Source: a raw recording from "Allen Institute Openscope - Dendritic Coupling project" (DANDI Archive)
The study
Awake head-fixed mice, free to run on a wheel, watch Gabor-patch sequences and natural movies whose learned patterns are violated in later sessions. Two depths of a visual area are imaged at once to ask whether coupling between apical dendrites and cell bodies depends on how well visual input matches predictions.

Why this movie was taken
It is one recording of many, not chosen for what it shows, from a session without violations. Male mouse 656228 (Cux2-CreERT2;Camk2a-tTA;Ai93, 95 days old), lateromedial visual area (LM); two-photon GCaMP6f in layer 2/3 pyramidal neurons, brighter when calcium rises. Left panel: nominal depth 46 µm, aimed at apical dendrites (may include upper somata). Right: 152 µm, aimed at cell bodies. A bright cell can ghost at the same spot in the other panel. Blank screen 0 to 9.8 s, then Gabor sequences to 50.1 s (four 0.3 s images, 0.3 s blank, every 1.5 s). Recorded running speed is 0 cm/s throughout. 160 frames over 50.12 s; three raw frames (9.5 Hz) averaged per frame, about 0.3 s, so single images are barely resolved. Motion-corrected and denoised by the authors; fixed contrast set separately per panel; shrunk; possibly rotated or mirrored. Scale not recorded.

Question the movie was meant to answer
What activity, if any, appears in each plane during the blank screen and the Gabor sequences, and how do the two planes compare?

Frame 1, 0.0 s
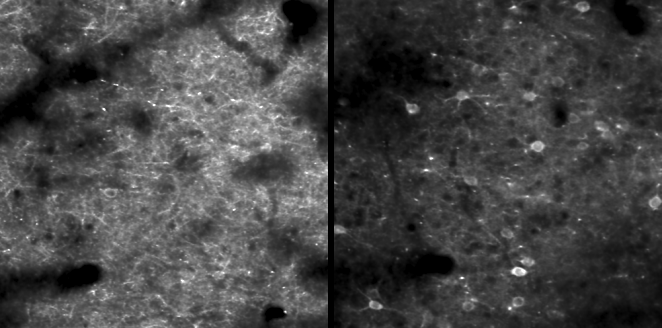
Layer 2/3 pyramidal neurons in LM, a higher visual area, are being sampled at two levels of their vertical tree. Their somata collect feedforward and local input on basal dendrites, while apical branches climb toward layer 1, where other work places much of the feedback and thalamic input. Spikes admit calcium at the soma and can back-propagate into the tuft, while synaptic or dendritic events can raise calcium locally, so GCaMP6f reports both. The experiment asks whether these compartments are coupled when visual input is predictable, first on a blank screen and then during Gabor sequences.

Now the mouse sits still before a blank screen. The superficial plane is a dense felt of fine processes, with a few beaded, brighter segments that are probably dendrites, though axons of labelled cells could contribute, and one ring-shaped soma. In the deeper plane, scattered somata appear as rings because GCaMP is largely kept out of the nucleus; a few extend proximal dendrites through dimmer neuropil. Unlabelled blood vessels leave dark gaps in both planes, and small dark holes are probably unlabelled or weakly expressing cell bodies.

Some somata and segments are brighter, but one frame cannot separate calcium activity from high resting expression; only changes over time will.

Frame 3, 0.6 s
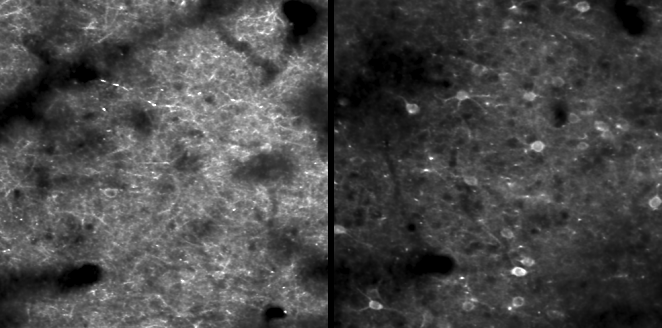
Two thin neurites change their calcium in opposite directions under the blank screen, while the cell bodies stay nearly steady. In the superficial plane, the beaded segment beside the large vessel brightens by 0.3 s and stays bright at 0.6 s, with several beads along its length rising together. This suggests calcium entering along a stretch of one process rather than at a single synapse. A back-propagating spike, a dendritic event, or spiking in a labelled axon could each do this. In the deeper plane, a fine process in the dim upper region fades over the same interval, most clearly at its brightest spot. Calcium there is probably being cleared after an event that began before the movie, with GCaMP6f lagging as it releases calcium.

No soma shows a clear matching rise, so neither event can be traced to an imaged cell body. The brightest somata hold steady, which fits high resting expression or sustained calcium rather than brief transients now.

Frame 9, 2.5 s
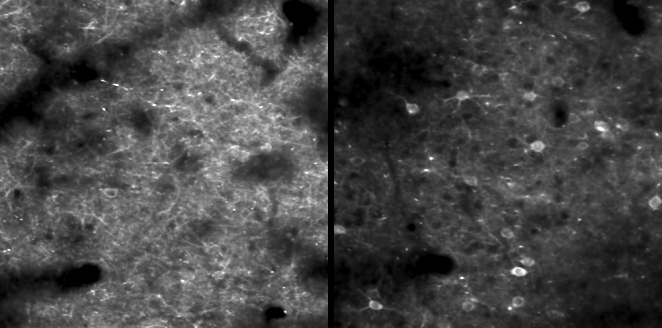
A layer 2/3 neuron in the deeper plane raises its somatic calcium without any patterned stimulus. In the small cluster of cells beyond the dark vessel, this soma dims slightly until about 1.9 s, then brightens abruptly by 2.2 s and stays bright at 2.5 s. A fast rise with slower decay is what GCaMP6f reports after a short burst of spikes, so this is probably spontaneous firing driven by ongoing cortical input. Most other somata hold steady, so the event is sparse rather than population-wide. No clear matching branch lights up in the superficial plane, but this neuron's tuft may lie outside that thin section or be lost among dense processes.

Meanwhile, the diffuse superficial neuropil appears to dim modestly after 0.9 s, perhaps because many small dendritic and axonal signals have subsided together. The beaded neurite beside the large vessel remains bright for about two seconds, suggesting repeated or sustained calcium entry, or a high baseline, rather than one brief event.

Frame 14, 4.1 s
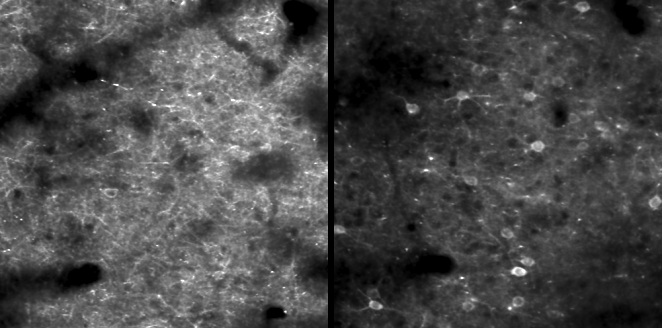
The neuron that fired spontaneously beyond the dark vessel now clears its calcium. Its soma is already much dimmer at 2.8 s, fades to a faint ring by about 3.2 s, and stays low through 4.1 s. A decay within several hundred milliseconds fits GCaMP6f after a short burst of spikes, with no sign of continued firing. Most other somata stay steady, so the deeper plane remains sparsely active under the blank screen.

In the superficial plane, a short, forked segment near the narrow vessel brightens at 2.8 s, is still clearly raised at 3.2 s and is back to baseline by 3.5 s. Calcium limited to one small branch is probably a local dendritic or synaptic event, but a back-propagating spike from a cell outside the imaged planes, or a labelled axon, could look the same. It follows the somatic rise by about half a second, too late to suggest simple back-propagation from that neuron. The beaded neurite beside the large vessel dims only a little, so its calcium is either still held up or its resting signal is high.

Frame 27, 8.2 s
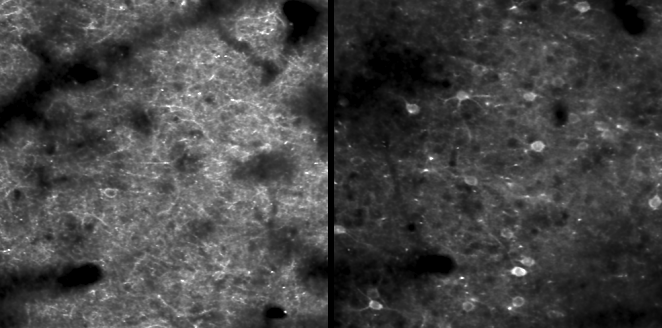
A set of processes spanning both planes now takes up calcium together, still without patterned stimulation. At 5.4 to 5.7 s, a long superficial branch near the vessels at the tissue edge lights along its length with about a dozen other superficial segments. In the same frames, several thin deep processes brighten, arranged around a blurred cell body just beside the neuron that fired at 2.2 s, and that blurred body rises slightly too. This arrangement suggests one neuron whose soma lies just outside the deeper section, with basal dendrites in that plane and tuft branches above, though two or more co-active cells are possible. By 6.3 s the long branch is nearly back to baseline. At 7.6 s the set is active again: the deep processes and some superficial segments recover almost fully, but the long branch reaches only about a third of its first rise, so branches may not be engaged equally.

Between these events, at 6.9 s, the soma that fired at 2.2 s brightens again and has largely recovered by 7.6 s. Small superficial segments nearby, but not directly above, rise with it; whether they belong to it is unknown.

The beaded neurite beside the large vessel fades from about 6 s and is faint by 8.2 s, so its earlier brightness was mostly prolonged calcium elevation, not resting signal.

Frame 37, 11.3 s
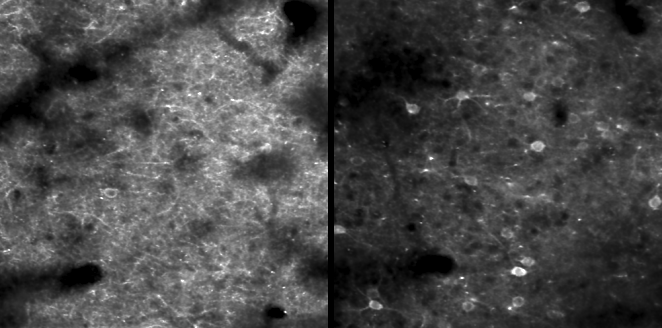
LM stays sparsely active as the Gabor sequences begin. The superficial neuropil brightens diffusely by a couple of percent at 11.0 to 11.3 s, near the second sequence, but similar swells came on the blank screen, so this need not be visual. Shortly before onset, a few beads near the narrow superficial vessel brighten from 8.8 to 9.1 s, then fade by 9.8 s. This fits calcium briefly entering one process, either a dendrite or a labelled axon.

In the deeper plane, an elongated structure, either a soma caught at its edge or a thick dendrite, starts to rise at 8.8 s as well, is well up at 9.1 s, peaks at 9.8 s and is low at 10.4 s. That peak coincides with Gabor onset, but the earlier rise makes spontaneous activity more likely than a visual response. It then rises again, less strongly, at 11.3 s. The structure and the beads start together but the beads fade first, so shared input is possible and a common cell is not shown.

Most somata hold steady, including the neuron that fired twice on the blank screen: their preferred stimuli may be absent so far, or averaging may hide small responses.

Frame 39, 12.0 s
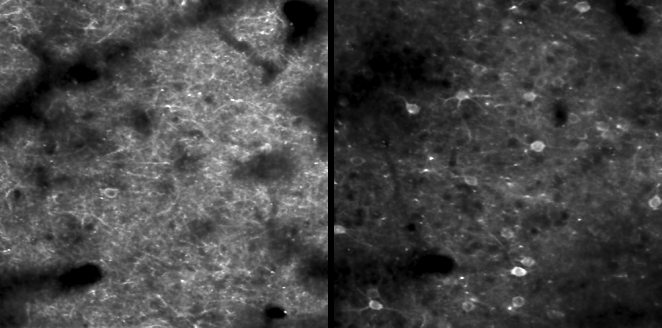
LM layer 2/3 stays nearly quiet through what should be the first half of the second Gabor sequence. No soma in the deeper plane shows a clear new rise; the elongated structure stays weakly raised from 11.3 to 11.7 s and then declines. The brightest cells, including those beyond the dark vessel, keep almost the same ring-like signal from 11.3 to 12.0 s, so the repeated stimulus brings no obvious shared burst of spiking here. Sparse, selective firing is typical of layer 2/3 in other work, and weak responses could be missed: under usual population-imaging conditions, often under 10% of single spikes are detected with these indicators (PMC8060029).

In the superficial plane, no individual dendrite or axon clearly lights up. The diffuse neuropil falls back from its brief swell at 11.3 s, probably as many small dendritic and axonal signals decline together. With neither compartment visibly active beyond this, the interval cannot show whether tuft and soma are coupled.

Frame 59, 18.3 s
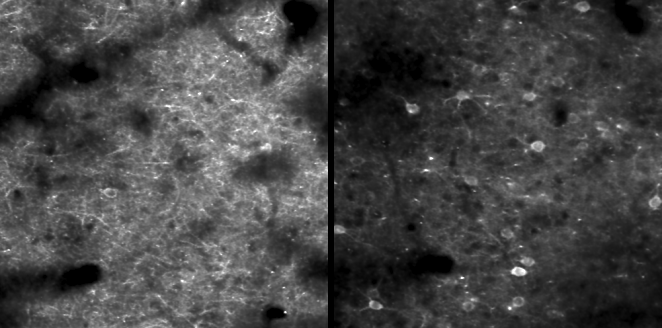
A compact superficial structure builds up calcium over several Gabor sequences, while the deeper somata stay almost silent. It sits at the edge of a broad dark vessel shadow, steps up near 13 s, holds a plateau until about 16 s, climbs to a peak near 17.3 s and has lost most of its signal by 18.3 s. A rise in stages suggests repeated calcium entry outpacing clearance, and it spans about three sequences without clearly following each one. Visual drive adding up is possible, but so is spontaneous activity. Its rounded shape fits the top of an upper soma or a thick apical dendrite cut across. No deeper cell at that spot brightens with it, so a ghost is unlikely.

Beside the narrow superficial vessel, a short row of beads brightens by 14.2 s, peaks near 15.4 s and stays partly raised until 18.0 s, probably calcium in one dendrite or axon. The two rises overlap but peak at different times, arguing against a single shared spike burst. Both fall as the whole superficial neuropil dims by about two percent near 18.3 s, so a drop in background activity may contribute to their end. Without a matching somatic rise, neither can be linked to an imaged cell body.

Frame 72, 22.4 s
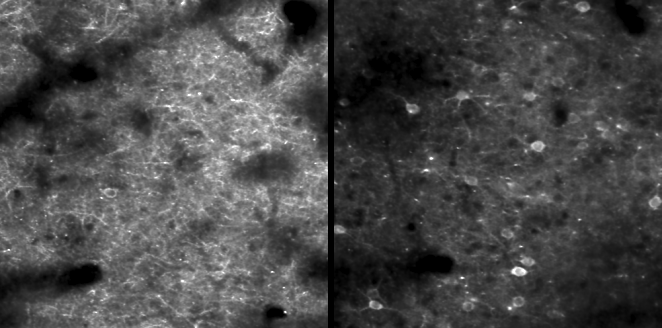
LM keeps producing brief, spatially restricted calcium events during the Gabor sequences, without a shared somatic burst. The superficial neuropil dips to its lowest level of the movie so far at 18.6 to 18.9 s, with a smaller dip below, then recovers within a second, probably as many weak signals subside and return together. Through that dip, a few beads beside the broad vessel shadow are bright: they are up by 18.6 s, remain raised at 19.5 s and fade from 20.2 s. They flank the compact structure, whose calcium has cleared, so they are probably a separate dendrite or labelled axon rather than a renewal of its event.

At 20.2 s, short superficial segments further from the shadow light up and are gone by 21.1 s. Small puncta appear at the same moment in the deeper plane, one of them at the same spot as a superficial segment and with the same time course. A process running between the planes could do this, but so could a ghost.

The brightest deep somata hold nearly steady. None of these events visibly recurs with each 1.5 s sequence, so visual drive remains unproven.

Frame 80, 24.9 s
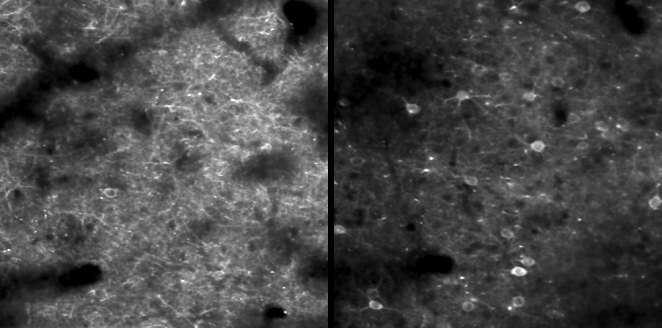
About ten short superficial processes scattered across the field take up calcium at the same moment, the main event here. They are near baseline at 23.6 s, beginning to rise at 24.0 s, bright at 24.3 s, half faded by 24.6 s and largely gone by 24.9 s, while a single deep punctum rises and falls with them. Such tight timing across the field suggests one branching axon or dendritic tree caught where it crosses the section, though several cells sharing a volley of input would look alike. No soma joins in, so the source is probably outside both planes. Beads between the ring-shaped upper soma and the nearby tissue edge belong to this event and outlast it slightly, still visible at 24.9 s.

In the deeper plane, another punctum in the upper neuropil is bright a little earlier, at 23.6 to 24.0 s, and then fades, while the bright somata hold steady. After the event the diffuse superficial neuropil dims by about two percent, probably as many small signals subside together. The episode spans well under one sequence and nothing similar came with earlier ones, so it is not an obvious visual response.

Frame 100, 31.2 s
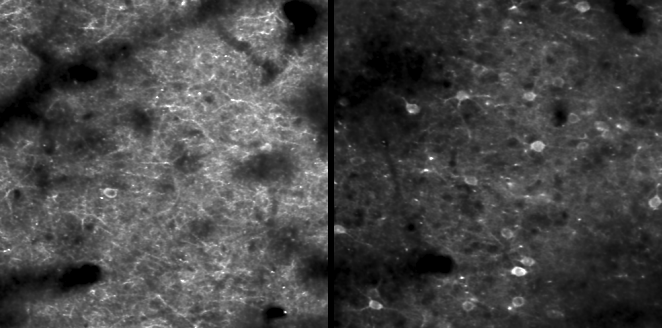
A compact superficial structure beside the broad vessel shadow becomes active again in two separate episodes. Its calcium is up at 25.8 to 27.1 s, back near baseline by 28.7 to 29.0 s, raised again at 29.9 to 30.3 s and low by 31.2 s. Repeated calcium entry fits this better than one sustained elevation; neither episode pulses with each Gabor sequence. No deeper soma at that spot rises with it, again arguing against a ghost.

The ring-shaped upper soma in the superficial plane brightens weakly around 28.4 to 28.7 s and stays up through 31.2 s, a modest, sustained rise that probably reports continued low-rate spiking in this unusually superficial cell.

In the deeper plane, an elongated structure in the upper neuropil brightens at 29.0 s, peaks at 29.3 s and has largely faded by 30.3 s. Its position suggests it is the one active around Gabor onset, either a soma edge or a thick dendrite. Superficial beads beside the narrow vessel rise weakly just after it, from 29.3 to 29.9 s; around onset the two began together. They may share input, but a fixed propagation between them is not shown. Most deep somata hold steady, so activity stays sparse.

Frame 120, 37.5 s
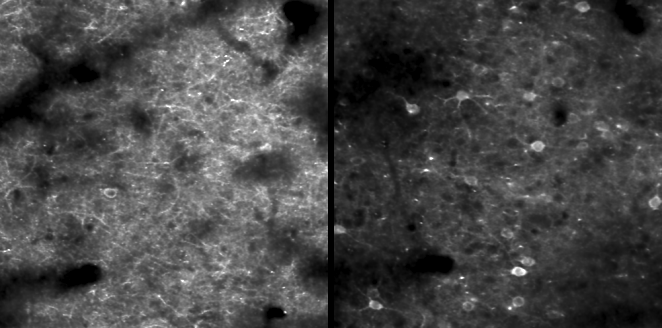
A deep-plane neuron fires a brief calcium transient, probably a short spike burst. This is the cell with one thin dendrite reaching toward the dim upper region. Its soma is unremarkable at 34.4 s, bright at 35.0 to 35.3 s and close to baseline by 35.6 s. Other somata do not join in, and this cell does not brighten again by 37.5 s, so one event cannot establish a visual response.

In the superficial plane, a tight cluster of beads beside the narrow vessel brightens by 34.4 s and persists. At 36.3 to 36.6 s a longer row of beads extending away from it lights up, then fades by 37.2 s, leaving the cluster. That row was part of the set active at 5.4 and 7.6 s, and the deep processes beyond the small round vessel that rose with it then do so again now. The same partners joining a third time, across both planes, strengthens the case for one neuron or a tightly linked pair. The long superficial branch stays dark on this occasion, so either calcium reached only part of the tree or that branch belongs to another cell.

The elongated deep structure also brightens briefly at 35.9 s, again alone.

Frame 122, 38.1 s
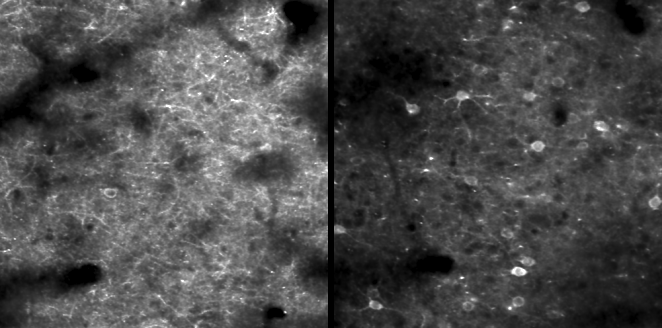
Both planes become active together, the broadest event so far. In the deeper plane at least three neurons raise somatic calcium within one frame: the soma beyond the small round vessel that fired on the blank screen, silent through the Gabors until now, a fainter cell in the upper neuropil, and the cell with several radiating proximal dendrites. A short bright dendrite nearby joins them, and the surrounding neuropil rises too. All are near baseline at 37.8 s and clearly brighter at 38.1 s, which suggests a short burst of spikes in each.

In the superficial plane, a branching set of processes around the narrow vessel brightens in the same frame, within a diffuse rise of the neuropil. None of it lies directly above the brightest soma, which argues against a ghost. It could be the tuft of one neuron, but several co-active cells could contribute.

The shared onset points to common input reaching many cells at once. By the nominal timing it falls at the end of one Gabor sequence and the start of the next, but earlier sequences brought no similar event, so a spontaneous volley remains possible. The bead cluster beside the narrow vessel stays bright.

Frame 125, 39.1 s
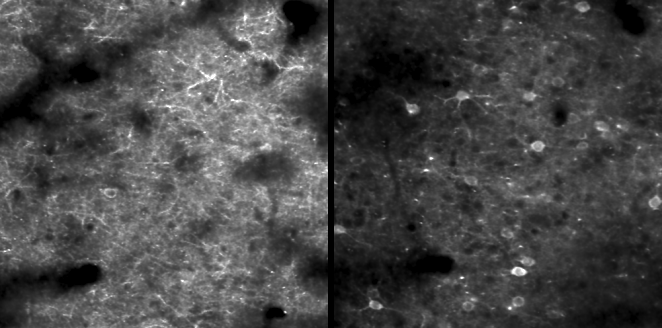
A large part of an apical dendritic tree takes up calcium, the most extensive superficial event so far, and it builds in two steps. Its branches are already well up at 38.1 to 38.5 s, along with the deep somata, then brighten further at 38.8 s and peak at 39.1 s, when they stand out sharply from the neuropil. The forked branch by the small dark hole nearer the tissue edge lags slightly and most of its rise comes in this second step, but it visibly joins the rest, so the whole is probably one neuron's tuft.

The deep neuron beyond the small round vessel and the cell with radiating dendrites peak at 38.5 s and are nearly back to baseline by 39.1 s. The first step could therefore share their spikes or their input, but the second comes while the deeper plane is quiet. The parent soma may lie outside that section, or the tuft may have generated its own dendritic event on top of the shared drive; either would do. In layer 5 cells of V1, almost every tuft transient had a partner nearer the soma (PMC6974354), which favours the first, though layer 2/3 may differ.

By nominal timing the tuft activates around the start of a Gabor sequence, but earlier sequences brought no such response.

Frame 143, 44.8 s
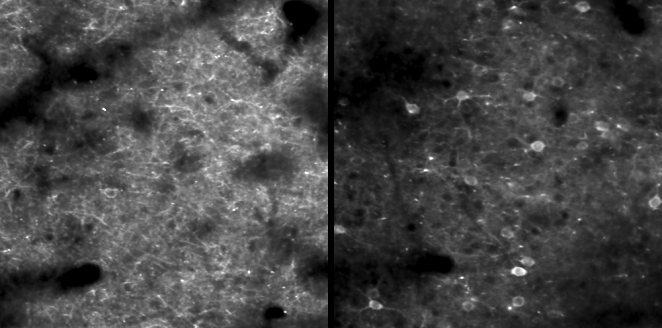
The tuft clears its calcium, and the deep neuron beyond the small round vessel starts to fire repeatedly. The tuft branches are much dimmer by 40.0 s and close to baseline by 41.0 s, fitting one event followed by extrusion and GCaMP6f decay. The soma, the same one that peaked at 38.5 s, brightens strongly again at 39.7 to 40.0 s, together with the cell bearing radiating dendrites, and then more weakly near 41.3, 42.9 and 44.4 s. These peaks come about 1.5 s apart, each near the nominal start of a sequence, so visual drive is now a real possibility; the weak ones may include neighbouring neuropil, and this cell was silent through the earlier Gabors. A faint glow directly above it at 40.0 s could be a ghost.

At 43.5 s a superficial branch beyond the large vessel brightens, fading by 44.4 s. The upper-neuropil cell that rose at 38.1 s then fires strongly, peaking at 44.1 s. In that same frame the set seen at 5.4, 7.6 and 36.6 s returns, with the long superficial branch and the deep processes around the blurred cell body again rising together. This fourth joint event, on Gabors as well as blank, is the clearest sign of activity shared between the planes. Most other somata stay steady.

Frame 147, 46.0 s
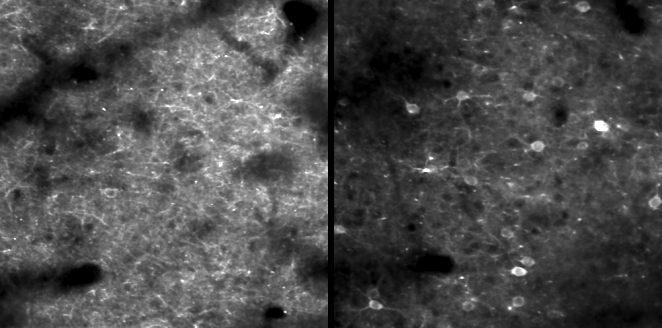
A deep layer 2/3 neuron starts a strong calcium transient, probably from a burst of several spikes. Its soma, beyond the small round vessel toward the tissue edge, is dim at 45.4 s, bright at 45.7 s and so bright at 46.0 s that its ring saturates. It is the cell that fired near 38.5 and 40.0 s. It has now peaked, strongly or weakly, near each of six successive sequence starts, which suggests but does not prove stimulus locking: it showed nothing through earlier Gabors and also fired on the blank screen.

The superficial plane joins in. By 46.0 s a compact structure close above this soma brightens, along with other short segments and beads. It sits about a soma's width to one side, so a simple ghost is less likely, and it could be this cell's apical dendrite. However, it also brightened at 43.8 to 44.1 s, when this soma was barely active, and hardly rose with the strong bursts at 38.5 and 40.0 s, so it may belong to another neuron sharing input.

At 46.0 s another deep cell, an elongated body beside the small dark gap, starts to light up with the fine dendrites that extend from both ends. Its timing differs from the active soma, so it is a separate neuron.

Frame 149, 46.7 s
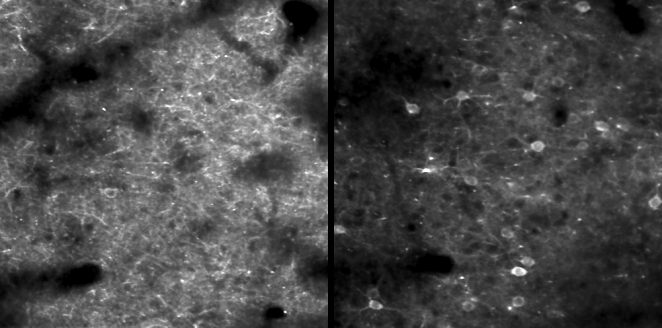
The strongly active neuron beyond the small round vessel now clears its somatic calcium. Its soma falls from saturation at 46.0 s to about half at 46.3 s and is approaching its earlier ring by 46.7 s. This fast decay fits GCaMP6f after one spike burst with no sustained firing, although saturation hides the true peak. The compact superficial structure close above it is still near its peak at 46.3 s and drops by 46.7 s, slightly later than the soma. That is compatible with a dendrite of this cell or with a separate one.

The elongated cell beside the small dark gap peaks later, at 46.3 s, with calcium spreading along fine dendrites from both ends before dimming by 46.7 s. Its different timing supports a second neuron firing just after the first. A small superficial spot almost directly above it rises and falls in step. This could be its apical dendrite on the way up, but it lies so close to the same position that a ghost cannot be excluded.

By 46.7 s, the superficial branch beyond the large vessel that lit at 43.5 s brightens again along its length, without a matching somatic rise. It probably reports a dendritic or axonal event from a cell outside the deep section.

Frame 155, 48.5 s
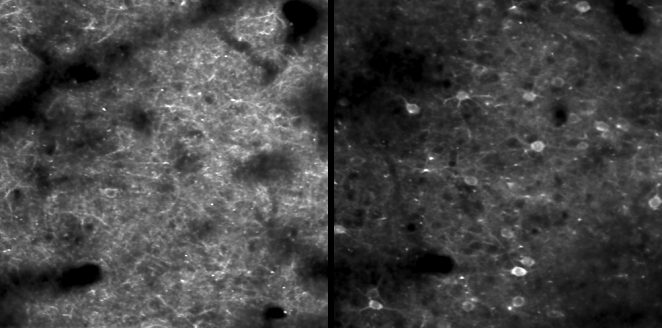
LM settles after the strong burst, with one further, smaller round of activity. In the deeper plane, the elongated cell beside the dark gap dims stepwise and is back to its resting bright spot by 48.5 s; its fine dendrites decline nearly in parallel, so body and processes appear to clear calcium at similar rates. The superficial branch beyond the large vessel also fades.

The neuron beyond the small round vessel fires again rather than merely recovering slowly: its soma falls to a trough at 47.0 s, rises clearly to a second, smaller peak at 47.6 s, then drops by 47.9 s. That peak again comes about one sequence after the last, near a nominal sequence start. A compact spot beside the soma at the tissue edge peaks at 47.3 s and decays over the next second, while that soma holds steady, so this is probably a dendritic or axonal event.

At 47.6 s the set spanning both planes is weakly active once more: the long superficial branch and a deep process near the blurred cell body rise together. This small event repeats their earlier partnership. The compact structure above the firing neuron shows no new rise, so that pairing gains no support here. The superficial neuropil then dims slightly.

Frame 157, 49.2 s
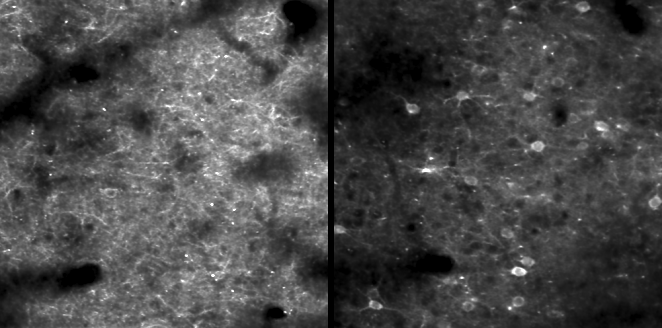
The neuron beyond the small round vessel fires again, one sequence after its last peak. Its soma jumps between 48.5 and 48.9 s, probably from a short spike burst, and is already falling by 49.2 s. Over the same interval, a short superficial branch slightly to one side of it brightens. It lies next to the compact structure that rose at 46.0 s but is a different process: that structure barely changes now, and this branch was nearly silent then. Each pairing has therefore been seen strongly only once, so neither establishes this cell's apical dendrite.

Many small superficial puncta scattered across the field also switch on together, starting at 48.9 s and strong at 49.2 s. Their point-like form and tight timing suggest boutons along a labelled axon, or several axons sharing a volley, more than one tuft.

In the deep plane, the elongated cell beside the small dark gap, active at 46.3 s, is faint at 48.9 s but strong again by 49.2 s, with the small spot almost directly above it rising too; dendrite and ghost both remain possible. A punctum in the upper neuropil lit at 24.0 and 40.0 s returns at 48.9 s. Most other somata hold steady.

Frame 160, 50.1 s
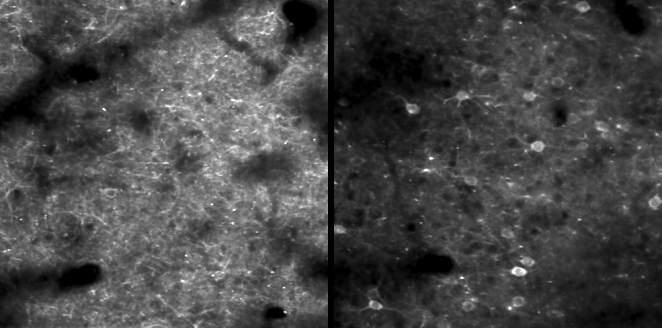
LM ends the recording by clearing calcium, with no clear new burst in any soma. The neuron beyond the small round vessel is already dim at 49.5 s and near its faint ring by 50.1 s, so its last burst was brief. The elongated cell beside the dark gap peaks at 49.5 s and then falls quickly to a bright remnant. The puncta in the upper deep neuropil are almost gone by 49.5 s.

In the superficial plane, the branch beyond the large vessel brightens briefly once more at 49.5 s, while the scattered puncta fade more slowly and many are still visible at 50.1 s.

Across the movie, both planes show sparse events on blank screen and Gabors alike. One deep neuron peaked near eight successive sequence starts from 38.5 to 48.9 s, the best hint of visual drive. But it was silent for the first 28 s of Gabors and fired on the blank screen, and no other cell shows such a run. The best evidence for activity shared between planes is the set of superficial branches and deep processes around a blurred cell body, which rose together on blank and Gabors; whether they are one neuron is not shown.

